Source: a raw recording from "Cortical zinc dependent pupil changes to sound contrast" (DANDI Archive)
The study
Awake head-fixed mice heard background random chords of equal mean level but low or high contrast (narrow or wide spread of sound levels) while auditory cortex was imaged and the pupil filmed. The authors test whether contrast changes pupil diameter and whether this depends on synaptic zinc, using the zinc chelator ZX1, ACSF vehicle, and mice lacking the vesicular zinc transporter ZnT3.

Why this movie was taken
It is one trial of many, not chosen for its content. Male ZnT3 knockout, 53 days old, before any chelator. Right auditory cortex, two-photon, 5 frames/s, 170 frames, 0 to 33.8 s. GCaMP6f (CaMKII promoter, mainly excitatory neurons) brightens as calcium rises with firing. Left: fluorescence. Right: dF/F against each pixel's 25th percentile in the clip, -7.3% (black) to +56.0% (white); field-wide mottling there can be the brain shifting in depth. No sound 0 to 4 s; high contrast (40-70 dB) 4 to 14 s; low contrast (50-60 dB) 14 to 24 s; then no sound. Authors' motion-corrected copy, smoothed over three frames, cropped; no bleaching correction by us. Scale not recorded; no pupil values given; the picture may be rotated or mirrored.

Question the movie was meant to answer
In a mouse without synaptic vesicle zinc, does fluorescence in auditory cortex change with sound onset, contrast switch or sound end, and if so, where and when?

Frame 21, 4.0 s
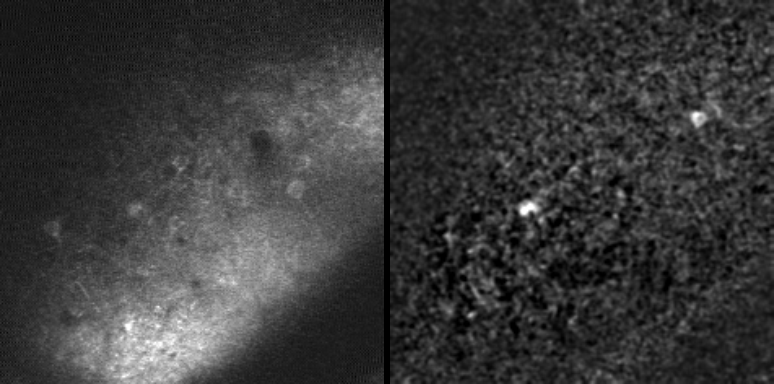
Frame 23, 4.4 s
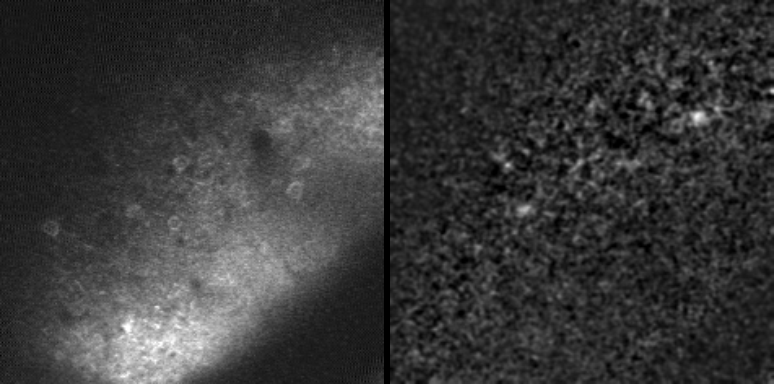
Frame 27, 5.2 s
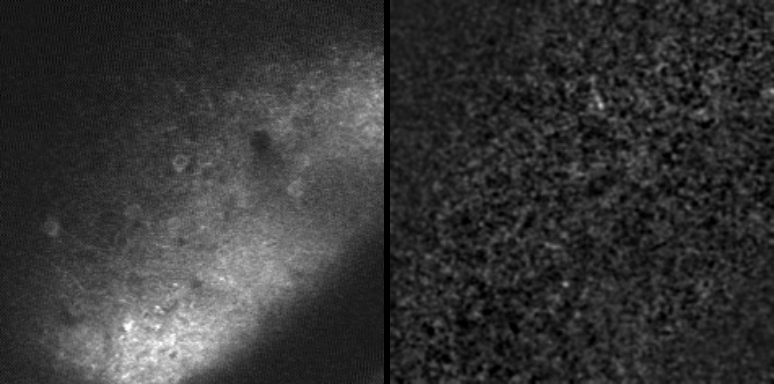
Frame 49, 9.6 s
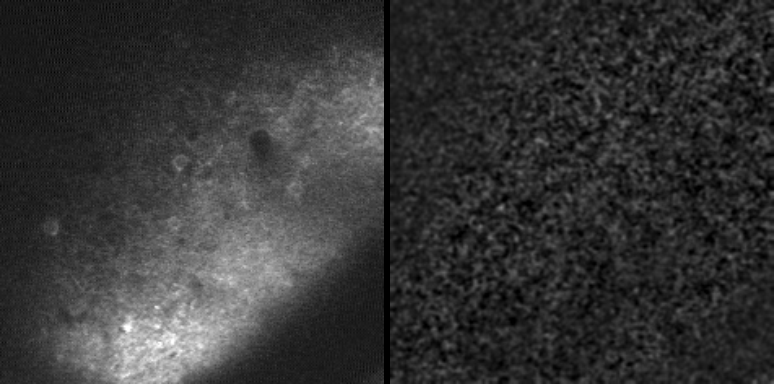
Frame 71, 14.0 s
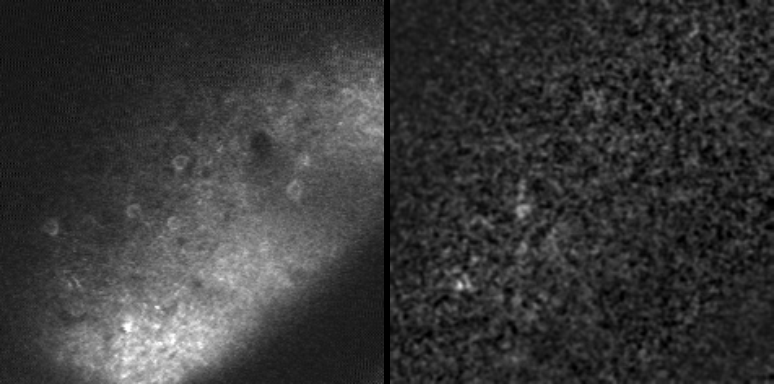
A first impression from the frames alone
The same neuron bursts with different companions in silence and in low contrast. Seen: at 2.8 s the soma burst is accompanied by three faint small sites. Sites at what look like the same positions are bright again around 27.4-28.8 s, when the soma is active in the post-sound silence. During its strong burst at 15.4 s in low contrast these three sites are not evident; the process and spots near the dark margin are bright instead. Inference: the soma may join one set of inputs or axons in silence and another during sound, so its bursts may not all be the same network event. The main alternative is that the imaging plane sat at one depth in the two silences and another at 15 s, exposing different processes.

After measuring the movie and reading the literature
A nerve fibre lit during two silent spells
In one trial a thin nerve process was bright during a nearby cell's strong burst before sound and its weak burst after sound, and dark when the cell burst strongly during sound, but one trial cannot show that sound is the reason or that the two are linked.

What cannot be tested comes first: one trial of one field, with no pupil or running record and no z-stack. Whether sound, state or chance separates the periods is therefore open, and nothing here tests zinc.

Seen. A mid-field neuron bursts strongly before sound (2.6-3.4 s) and in low contrast (15-15.8 s), and weakly after sound (27.4-28 s). All three named sites are bright in both silent bursts (2 of 2) and at baseline in the strong sound burst (1 of 1), judged against 400 random sites. The two strong soma bursts are alike (157 and 129 units), but P3 reads 71 and -1.4. The first reader's observation holds.

The grouping does not. P2, P3 and a segment between them co-vary as one curved process (r 0.87, random sites at most 0.47; 0.88-0.89 on every third frame). It is probably part of another cell: dark when the soma bursts in sound, bright at 30-33.8 s when the soma is quiet. P1 is a different source, with its sound-period peak at 22 s in low contrast. The near-margin spots match the soma in two of four peaks.

The idea that the soma joins the process in silence is weak. Only 3 of 6 silent soma peaks coincide with a process peak, no better than chance (p 0.31), and one of four process peaks has no soma peak. The post-sound correlation of 0.55 drops to 0.44 (p 0.053) once motion and mean brightness are removed, though only 0.75% of random sites correlate as well. The process's preference for silence is suggestive (P3 p 0.024, P2 0.065, uncorrected and post hoc).

Could processing have made this? The clip is a single plane, not a projection, but it is motion-corrected, smoothed over three frames and 8-bit. Smoothing spreads events by a frame and cannot remove a burst for 20 s. A depth change is unlikely: the static picture at 3 s equals that in sound, and detected displacements at 4 and 24.4 s do not reveal the process strongly. A dip in pattern match at 15 s, and near P2 at 27-29 s, goes against full exclusion.

In five other mice, sites active in both silences but not in sound never exceeded chance, with a detector that misses such faint processes. Overlap of companions within against across sound states favoured within in three movies, confounded by time, and went the other way in one with few pairs.

Filipchuk et al. (PMC9534770) already show separate ongoing and sound-evoked assemblies with most neurons in both. What remains is one unreplicated example. The source paper's text was not available.

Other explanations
1. Slow state (arousal, movement) or chance timing independent of sound (about 30%). For: one trial, two spells, post hoc p 0.02-0.07; the process follows field brightness after sound (r 0.56). Against: nothing decisive. Not excluded.
2. Imaging depth differs (about 7%). For: around the sites the static pattern dips at 15 s (0.953 against 0.965 +/- 0.006 near P3; 0.929 against 0.948 near P2); near P2 it also dips to 0.936 and 0.932 at 27-29 s, when P2 is bright; projection on a silence-minus-sound axis is slightly negative at 15 s (-0.23, -0.17) and positive at 28-29 s (0.37, 0.28). Against: at 3 s the pattern is baseline (0.967, 0.950; projection 0.05, 0.12) although the sites are bright; true displacements at 4 and 24.4 s are detected (down to 0.77) and raise P3 little, about 6% and 1%; the two silences share no residual pattern (-0.07, -0.10).
3. S's own neurites (about 2%). Against: dark in an equal S burst, bright when S is quiet.
4. Display, saturation or noise (about 1%). Against: present in both panels and beyond 400 random sites.

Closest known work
PMC9534770 (Filipchuk et al. 2022), opened. Same: two-photon imaging in awake mouse auditory cortex; ongoing and sound-evoked assemblies differ; about 2/3 of neurons join both, about 1/6 prefer ongoing events and are more active in stimulus-free periods; thalamic boutons also separate the two. Differs: population statistics over many trials and brief sounds, no single soma with one local process, no long contrast backgrounds; ZnT3 knockout was not mentioned in the passages read. What is left as new here is one unreplicated example in one ZnT3-knockout mouse.
PMC10499203, passages opened: ongoing auditory-cortex activity encodes running speed, which is the state rival.
PMC5876454, passages opened: zinc gain; the passages returned say nothing on silence-specific processes.
PMC2214813, abstract only: varied response types in unanesthetized auditory cortex.

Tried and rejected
My earlier claim that soma and process rise together four times in silence: peak matching finds 3 of 6, at chance. At 1.0 s P3 rises but P2 barely does, so no combined peak is counted.
Silence-preference p about 0.1 came from regression on shift, components and mean brightness, which shrank even the soma burst (z 34.9 to 16.5); replaced by raw values.
Annulus-subtracted traces were noisy for P1 and P1b.
Site detection missed P2/P3 at the high threshold and P2 at the lower one; motion rejection dropped up to 40 and 73 frames.
P1b (219,151) brightens at 3 s only and does not repeat.

